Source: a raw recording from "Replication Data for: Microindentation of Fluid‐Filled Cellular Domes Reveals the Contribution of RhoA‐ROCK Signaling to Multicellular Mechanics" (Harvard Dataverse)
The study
The authors indent fluid-filled domes, places where a cultured cell monolayer lifts off the dish, with a micro-tensiometer to test the role of RhoA-ROCK signalling in multicellular mechanics. Cell type and species are not stated; a lab sheet suggests iPSC-derived choroid-plexus-like epithelium (inferred).

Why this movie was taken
It belongs to a permeability assay with 4 kDa dextran, in which nine fields were each recorded twice at '0hr' and twice at '2hr' of Rho activation, with no untreated time-matched control. This is field 6, third of its four recordings, labelled '2hr' (Rho Activator II, inferred; dose unknown) and begun 160 min after the first baseline began. Live monolayer, top view. Grey is 488 nm-excited fluorescence, inferred to be the dextran; darker areas then have less dye in the optical section. There is no recorded cell label, domes are not annotated, and the bright specks are unidentified. One confocal plane, 4x/0.2 NA, field 3.1 mm wide; 7 frames, 86 s apart, 0 to 518 s. Dextran and drug addition times are not recorded; no stimulus is recorded during the movie. Contrast is fixed, set per movie, with the brightest specks clipped, so brightness cannot be compared between movies.

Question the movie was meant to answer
With Rho activator present, does the dextran signal change over about 9 min, and where in the field?

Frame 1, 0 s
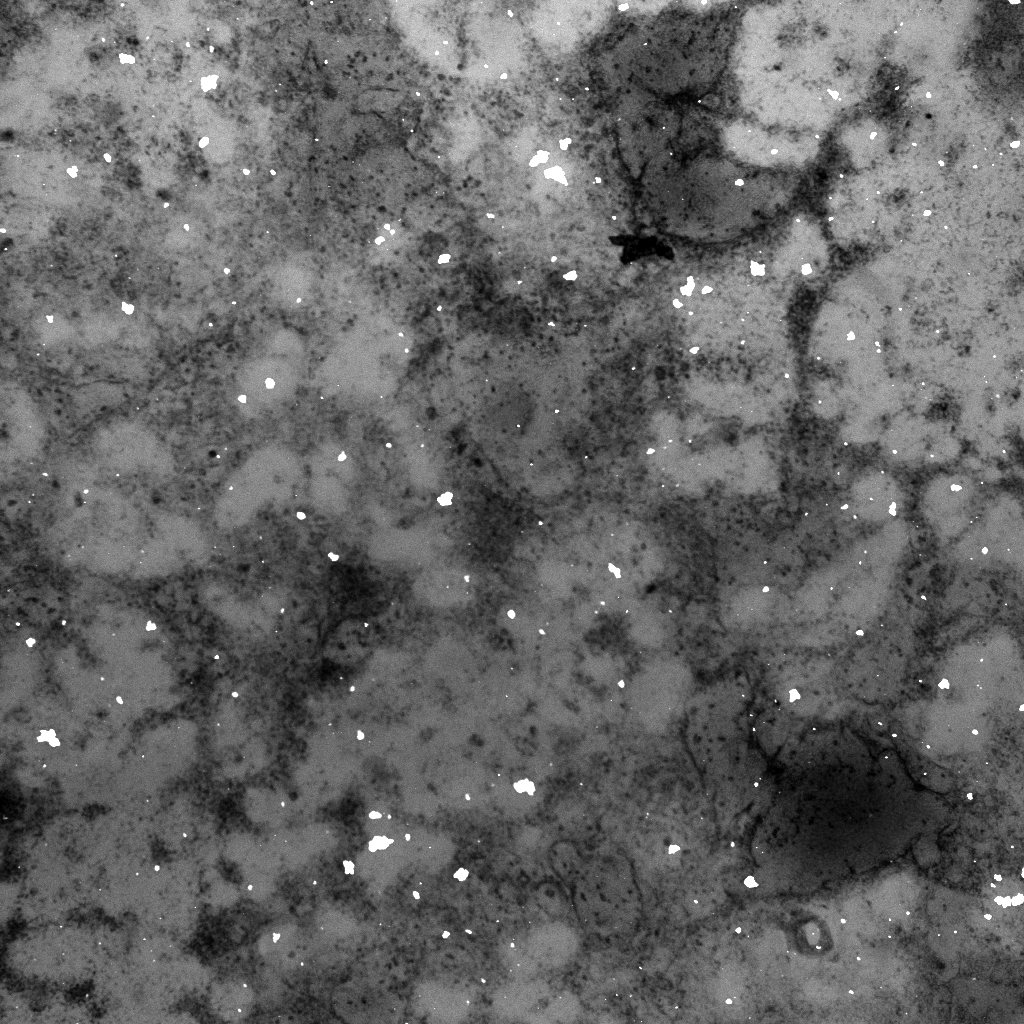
The system is a living epithelial sheet, probably choroid-plexus-like, whose cells separate two fluid compartments. In epithelia of this kind, ion pumps drive salt and water across the layer while tight junctions limit leak between cells; fluid trapped underneath lifts patches of the sheet into domes. RhoA, acting through ROCK, raises actomyosin tension, which can stiffen the cortex and, when strong, pull on junctions and loosen the seal. The 4 kDa dextran is small enough to report such leak, since intact cells largely exclude it. The movie asks whether dye is still redistributing late in Rho activation.

At this start the dextran is already unevenly distributed. Smooth, dye-rich patches probably represent fluid in the optical section, while the darker, granular tracts between them are probably cells or cell-dense ridges displacing dye. A large dye-poor area at lower right darkens smoothly toward its middle and is bordered by thin, branching dark lines, as a raised dome holding dye-poor fluid with folded cells at its edge might look; a second dye-poor area at upper right is similar. Thicker tissue or a tilted sheet could also exclude dye here. One frame cannot show whether the barrier is leaking, nor attribute this pattern to Rho.

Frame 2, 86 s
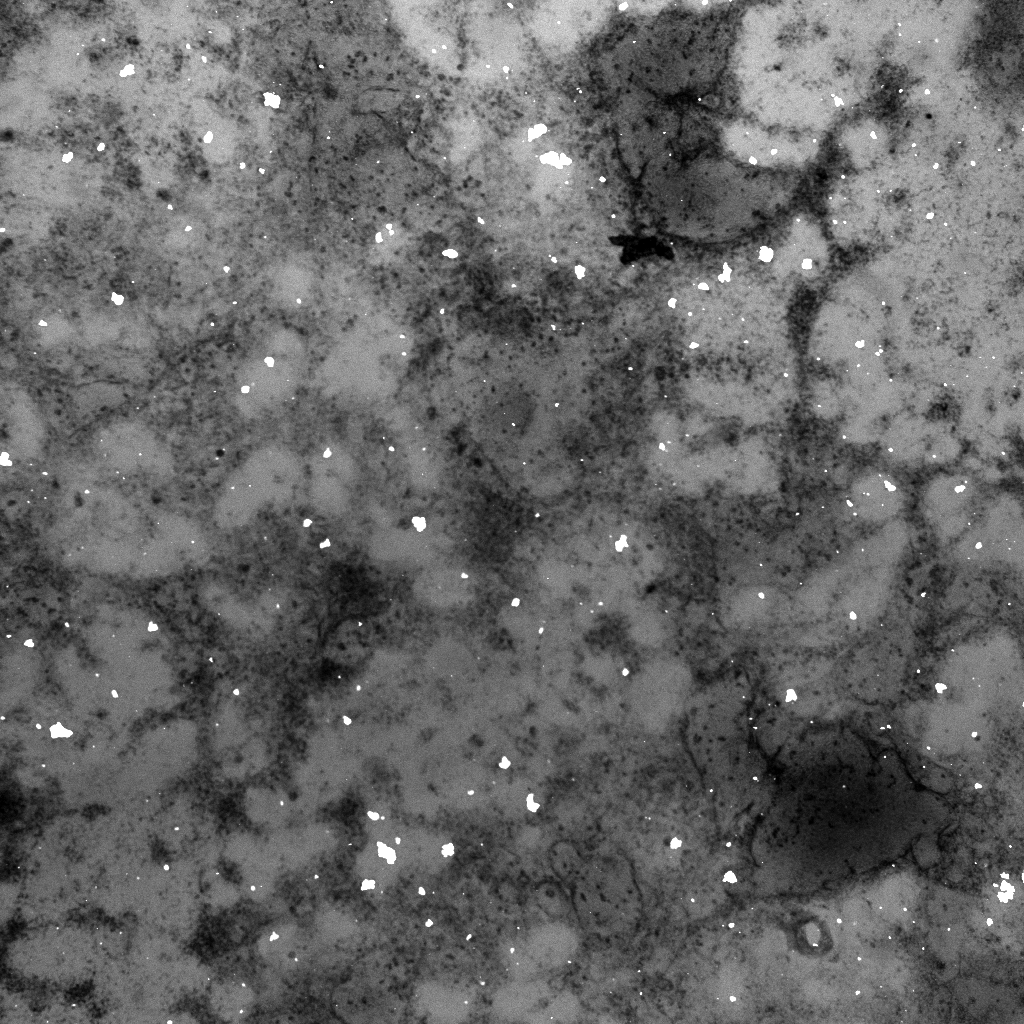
The sheet holds its arrangement over this interval: the dye-rich patches, granular tracts, folds and both large dye-poor areas keep their outlines, and relative shading changes by no more than about 1%. A 4 kDa dextran should diffuse roughly 200 µm through open fluid in 86 s (from its measured mobility in water, PMC3821608), so a sharp dye edge in free liquid would blur. The persistent edges therefore suggest that cells, or sealed fluid beneath them, keep dye out, although stable tissue height within a thick optical section could look the same. Slow leak remains possible, and no dome visibly collapses or swells.

What does move is the bright specks, the larger ones typically by about 45 µm and a few by more than 100 µm, in different directions, while the folds stay put. These are probably clumps or debris loose in the fluid. Brownian motion is too weak for such large particles, so local currents probably carry them; cilia are one speculative driver. Near the upper dome-like area two clumps meet and now form one mass. Some specks barely shift. One at the wall of the small ring below the lower dome-like area moves only about 13 µm, as if confined in a pocket of the tissue.

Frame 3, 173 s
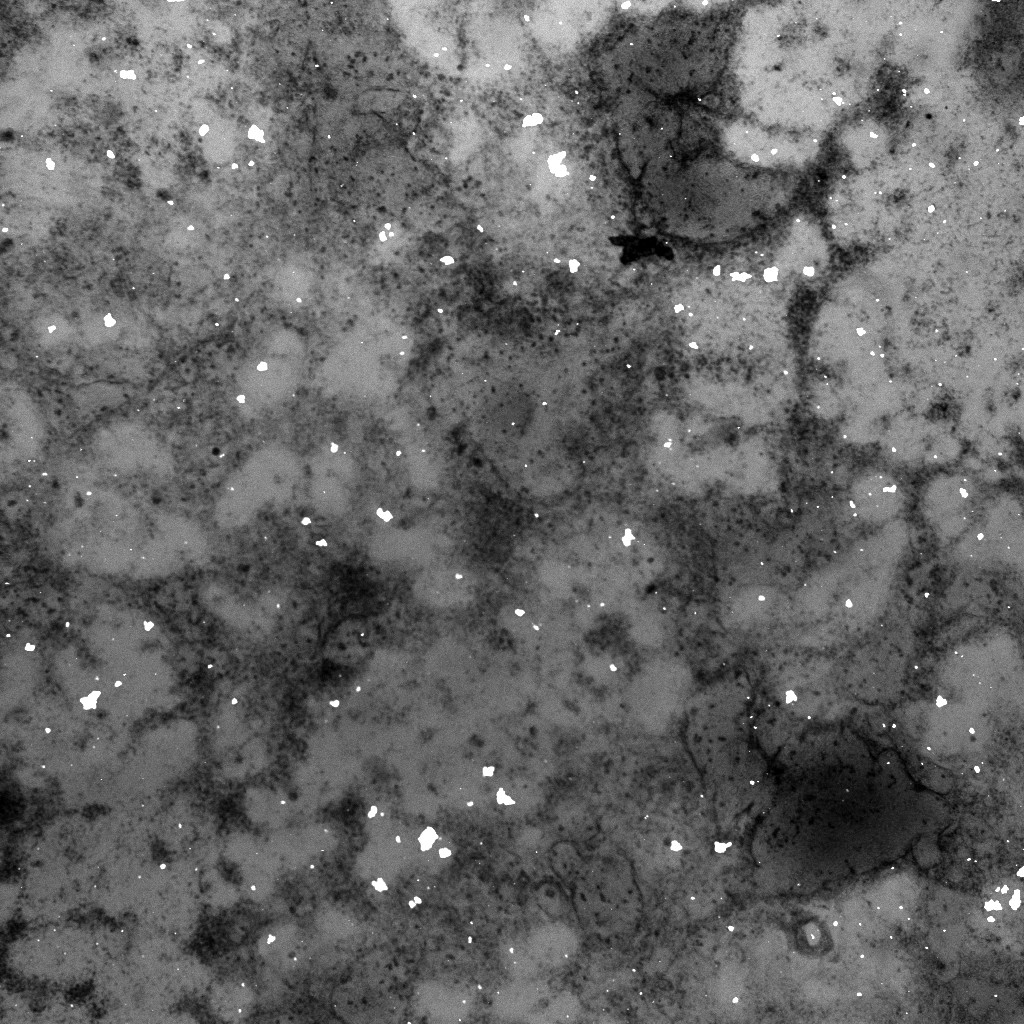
The epithelial sheet is still holding its shape and its dye pattern nearly three minutes in. The folds beside both large dye-poor areas stay in place, so there is no sign of a dome collapsing or of a tissue-scale contraction that would draw the folds together. Shading differs from the start by no more than about 2% across most of the field, although the middle of the upper dome-like area is slightly darker, a change still close to the measurement noise. If the dye-poor areas are sealed fluid, any leak is slow. A leak balanced by pumping, or one already complete elsewhere, would look equally steady, and junction-scale changes are too small to resolve at 4x.

The fluid carries the clearest activity. In the lower left, large clumps travel roughly 60–130 µm, some in opposing directions, while smaller neighbours barely shift. That mismatch argues against stage drift or one uniform flow; it fits local eddies, or clumps lying at different heights with some touching cells. Net speeds near 1–1.5 µm/s are slow enough for thermal convection, and choroid plexus cilia are described as non-motile once mature (PMC4325912), so cilia need not be involved. The speck inside the small ring leaves the wall and moves about 25 µm to the middle of the hollow, so it is loose inside that pocket rather than stuck.

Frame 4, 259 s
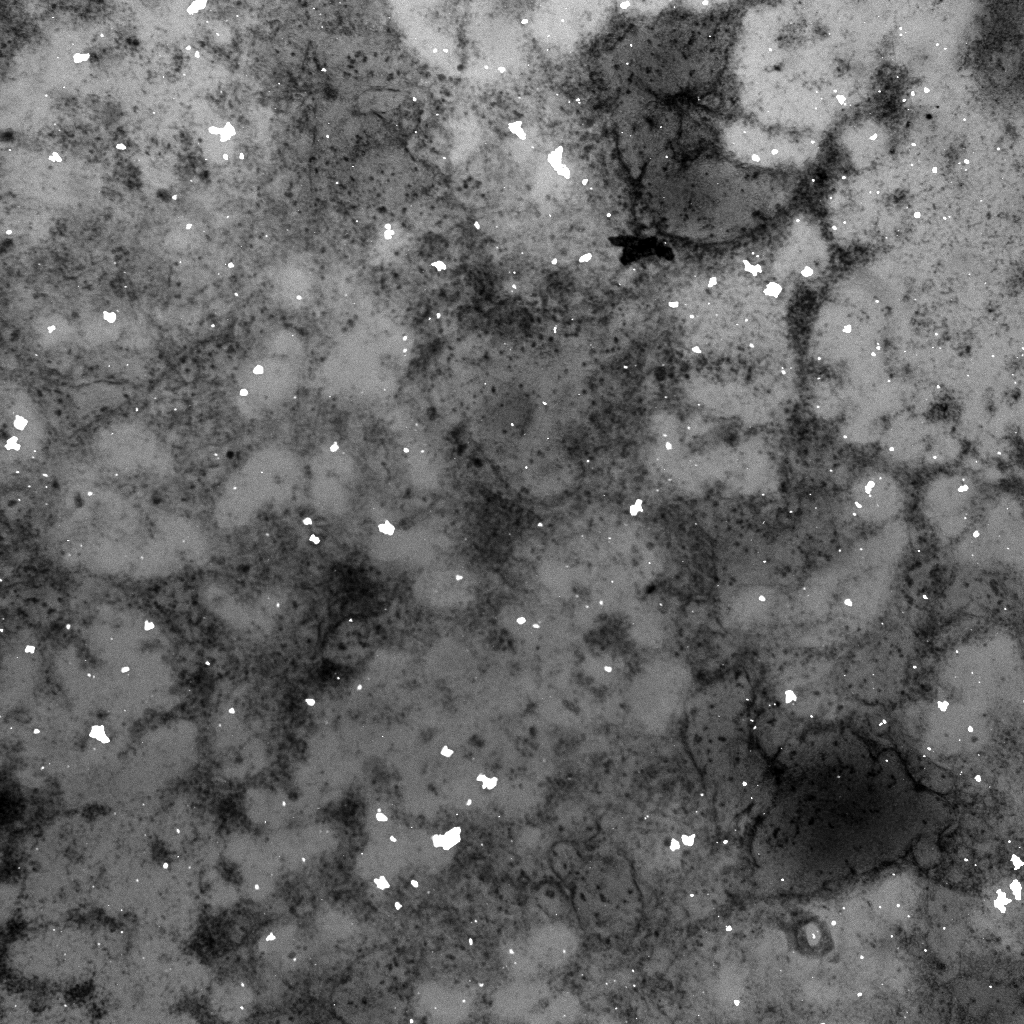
The epithelial sheet remains mechanically steady past four minutes: both dome-like areas, their folds and the dye-rich patches keep their outlines. Rho activation, already long under way, is therefore driving no visible collapse, contraction or bulk dextran influx over this interval. A faint trend is emerging inside the upper dome-like area, where the middle has dimmed by about 2.5% since the start, compared with equally bright tissue elsewhere, while the part nearest the lower fold has gained about 1.5%. Opposite signs side by side suggest a slow change in tissue height or tilt, or focus drift over uneven tissue, more than dye simply leaking in.

The fluid keeps circulating, with clumps moving up to about 150 µm in various directions. In the lower left, a large clump and its smaller neighbour now form one elongated mass, and near the upper left two others also meet, so they have either stuck together or merely overlap in depth. Beside the lower dome-like area, a clump drifts about 105 µm over dark granular tissue without disturbing that texture, which suggests that open fluid lies above the tissue and that it does not wall off the full imaged depth. No large clump lies over the lower dome-like area in either frame, as if raised tissue there left less room, but chance could explain this.

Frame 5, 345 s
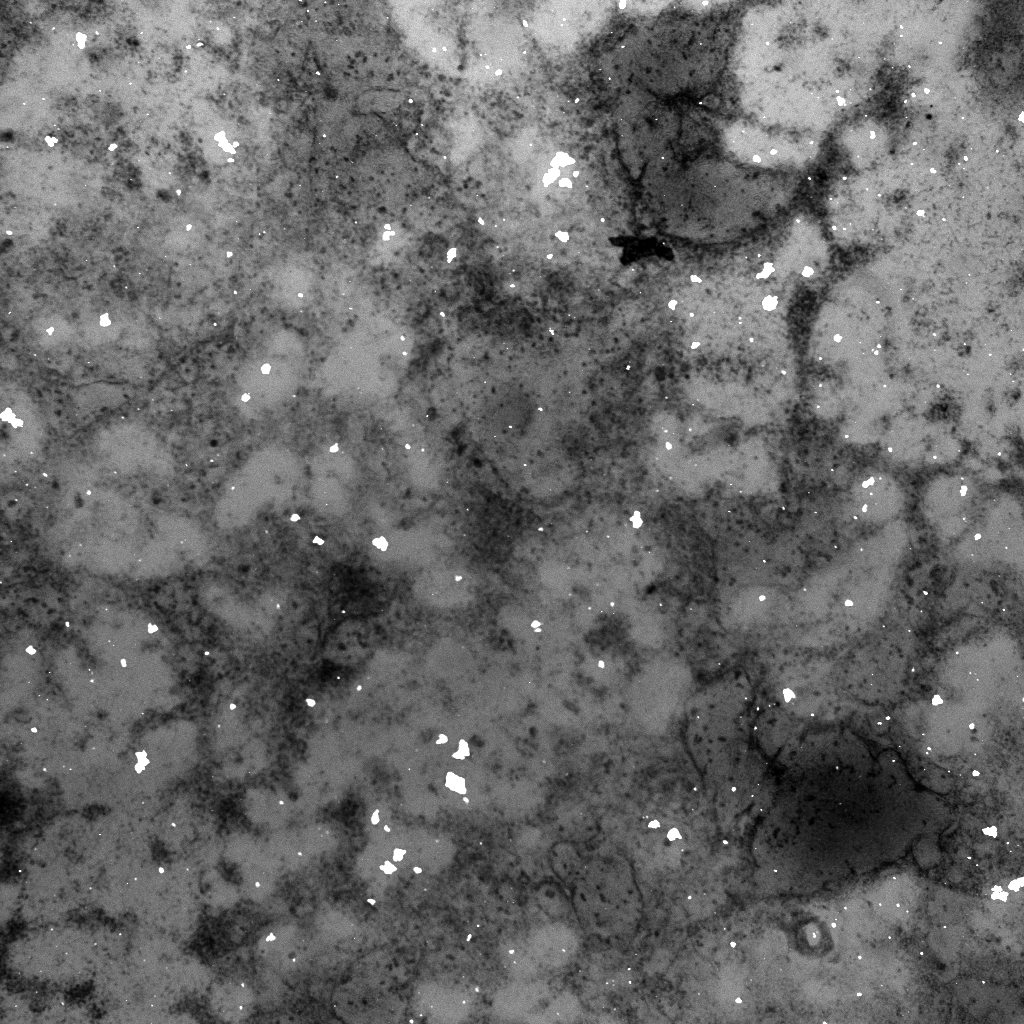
The epithelial sheet shows no visible contraction or collapse at almost six minutes: the folds hold position and the dye-rich patches keep their edges, so neither rapid dextran entry nor a contraction wave is under way. Tension could still be high, because a sheet whose pull is balanced by its attachments would not move. The faint trend in the upper dome-like area continues. Its middle is now about 3.5% dimmer than at the start, relative to equally bright tissue elsewhere, and the parts on either side about 1–3% brighter, as a slow change of relief or of focus would give.

In the fluid, clumps typically drift about 45 µm, some by more than 100 µm. Near the upper dome-like area, separate clumps have become a tight cluster, and a pair at the left margin now forms one mass. The mass that formed earlier in the lower left has probably moved about 170 µm but is roughly a quarter smaller, and a clump close to the missing size has appeared nearby. It has therefore probably come apart, which favours overlap or weak contact over firm adhesion, though identity is uncertain at 86 s spacing. In the left half, a small, round, dye-poor body jumps about 60 µm across fixed granular texture, so it is loose in the fluid, probably a detached cell or a bubble. The speck inside the small ring stays in the middle of the hollow.

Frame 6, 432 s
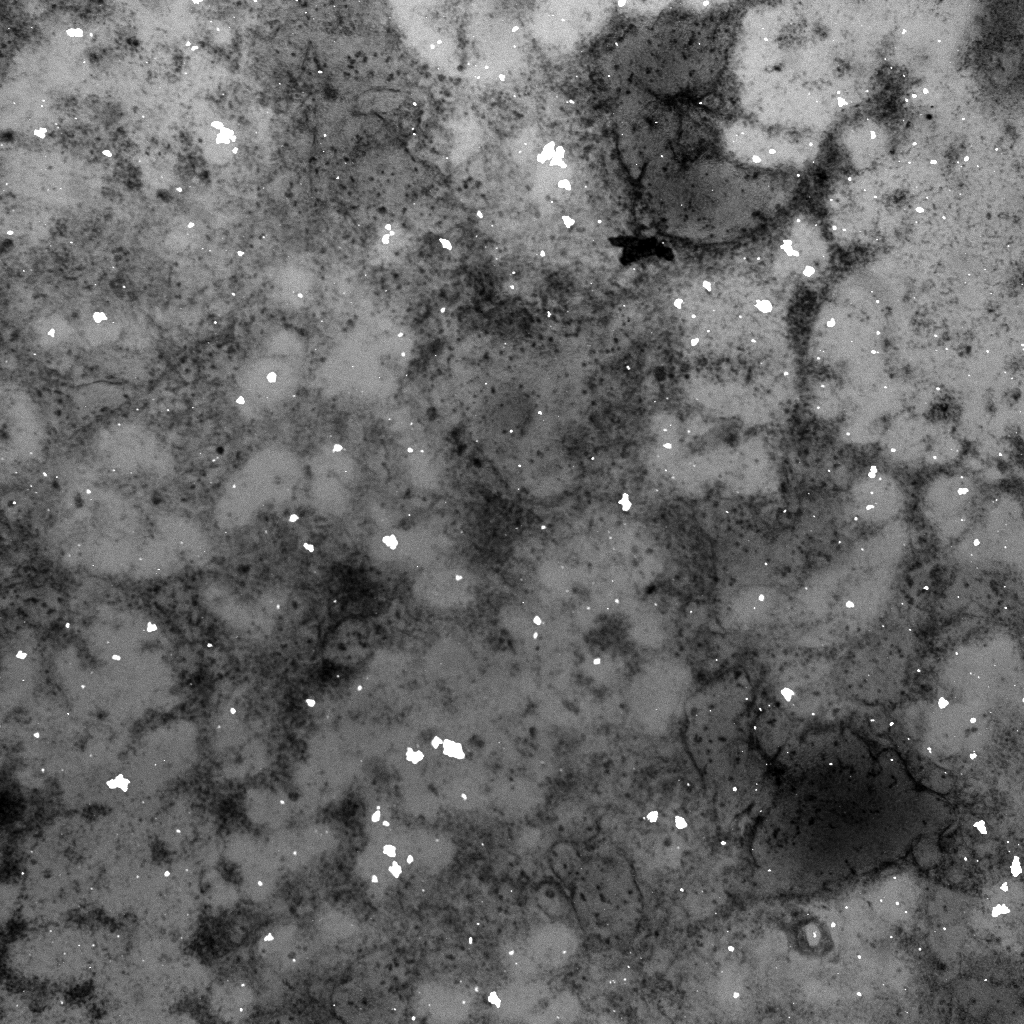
The epithelial sheet still shows no visible contraction or collapse after seven minutes. Both dome-like areas, their folds and the dye-rich patches hold their outlines. Under Rho activation the tissue changes only slowly here: the middle of the upper dome-like area has dimmed by about 4% since the start and its two flanking parts have gained 2–3%, compared with equally bright tissue elsewhere. A leak into one shared space would be expected to brighten all three, so slow reshaping or focus drift fits better.

The small, round, dye-poor body in the left half shifts about 30 µm, partly back the way it came, while the granular texture around it stays fixed. It is probably a detached cell or a bubble loose in the fluid. That fits dye filling the liquid and being displaced by objects, and implies that most of the stationary dark grains are attached to the sheet.

Clumps still drift in different directions, typically by about 40 µm and at most about 150 µm, and one has entered at the bottom. The mass seen at the left margin is gone, probably carried out of the field. The large lower-left mass turns as it moves and keeps its size, with a smaller clump now touching it. The cluster near the upper dome-like area moves about 40 µm away from a clump that had lain almost against it, so closeness there did not mean attachment.

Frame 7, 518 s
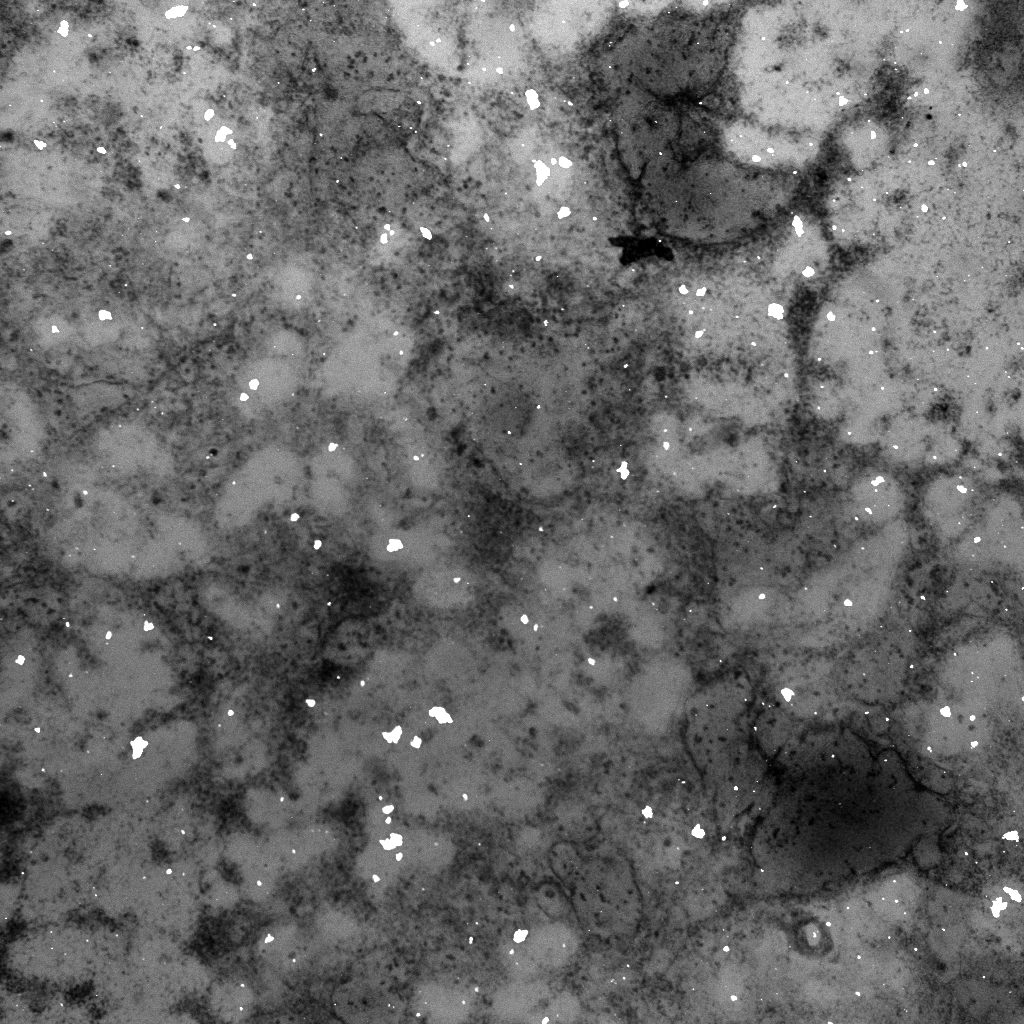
The epithelial sheet ends the recording with both dome-like areas, their folds and the dye-rich patches unchanged in outline, and apart from a uniform drift of 1–2 µm its texture has shifted sideways by about 2 µm or less almost everywhere. Over about nine minutes, therefore, there is no dome collapse, contraction or large redistribution of dextran. The domes are not perfectly steady, however. Compared with equally bright tissue elsewhere, the middle of the upper one has dimmed by about 5% while its flanking parts gained about 2–3%, and the centre and left of the lower one gained about 5% while its right flank lost about 2%. Slow reshaping or tilting of the tissue could do this, as could focus drift; a little dye entry into the lower dome is also possible. This does not show that the barrier is intact or that Rho has no effect: leak could have reached a steady state during the preceding hours, and this view cannot resolve individual junctions.

The fluid is still moving. Clumps typically shift about 60 µm, the fastest more than 100 µm, and the small dye-poor body moves another 20 µm or so over fixed texture. In the lower left, two neighbouring clumps now form one mass, while a small clump that had touched a larger mass moves off. The clusters near the upper dome-like area and at the upper left have both come apart into smaller clumps. Contacts thus form and break, so sticking is at most partial. The speck inside the small ring remains in the middle of its hollow.

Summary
The system is a living epithelial sheet, probably choroid-plexus-like. In such sheets, ion pumps draw fluid across the cells, tight junctions limit leak, and trapped fluid lifts domes. RhoA-ROCK tension can stiffen cells or strain their seals.

Here the dextran probably fills open fluid, while cells, ridges and two dome-like areas contain or display less of it. From 0 to 518 s the sheet kept this arrangement: the domes did not visibly swell or collapse, the folds stayed in place, and no contraction wave crossed the sheet. Apart from a uniform drift of 1–2 µm, texture shifted sideways by about 2 µm or less almost everywhere. Shading inside both dome-like areas did change slowly, by up to about 5%, some parts gaining and others losing. Slow reshaping or focus drift could explain this. Balanced tension or slow, steady leak could otherwise look the same.

Only loose material clearly moved. The larger clumps drifted in different directions throughout, typically about 45 µm between frames and at most about 170 µm, probably carried by local currents. Clumps drift similarly far in a baseline recording of another field, so this needs no Rho effect. Some met by 86 and 259 s; one joined mass had probably come apart by 345 s, and two clusters had by 518 s, so their contacts are at best partly adhesive. One speck crossed the hollow of the small ring by 173 s and then stayed in its middle.

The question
By eye the dextran signal does not change. Measured against equally bright tissue elsewhere, it does so slightly, and mainly in the dome-like areas. In the upper one, the middle dimmed by about 5% by 518 s while the parts on either side gained about 2–3%, building up progressively from 86 s. In the lower one, the centre and left gained about 5% and the right flank lost about 2%. Most dye-rich patches and tracts stayed within about 2%. The whole field also brightened by about 2.6%, flickering from frame to frame; a baseline recording of another field drifted by about 5%, so this is not evidence of leak.

The movie answers only partly. It argues against large, rapid redistribution during these nine minutes. Neighbouring gains and losses fit a change in tissue height, or focus drift over relief, better than simple dye entry, but slow entry into the lower dome remains possible. Domes in two baseline recordings of other fields also changed by several per cent, so nothing here is specific to Rho. The movie cannot show whether dye crossed earlier or whether Rho altered permeability, because addition times and an untreated time-matched control are missing.

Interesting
1. The lower dome-like area, roughly 500–600 µm wide, keeps a smooth dye gradient over about 300 µm from centre to rim. Free 4 kDa dextran should largely even out over that distance within several minutes (mobility from PMC3821608), so sloping tissue or a maintained barrier is more likely than a freely mixing dye gradient (moderately sure). Z-stacks with a membrane dye, plus photobleaching inside the area, would separate these.

2. A small, round, dye-poor body in the left half moves back and forth, about 55 µm from its start by 259 s, about 60 µm the other way by 345 s, and near its start again by 518 s. At least two other faint dye-poor bodies, near the lower dome-like area, also drift. They could be detached cells or bubbles in reversing currents or on tethers (sure of the motion, unsure of the cause). Faster imaging with a nuclear dye and tracer beads would help.

3. The shading of the upper dome-like area changes in bands of opposite sign, as if its surface were slowly tilting or sinking between folds (sure of the signal change, low confidence in the cause). Repeated z-stacks with a membrane dye and fixed focus beads, with and without Rho activator, would test this.

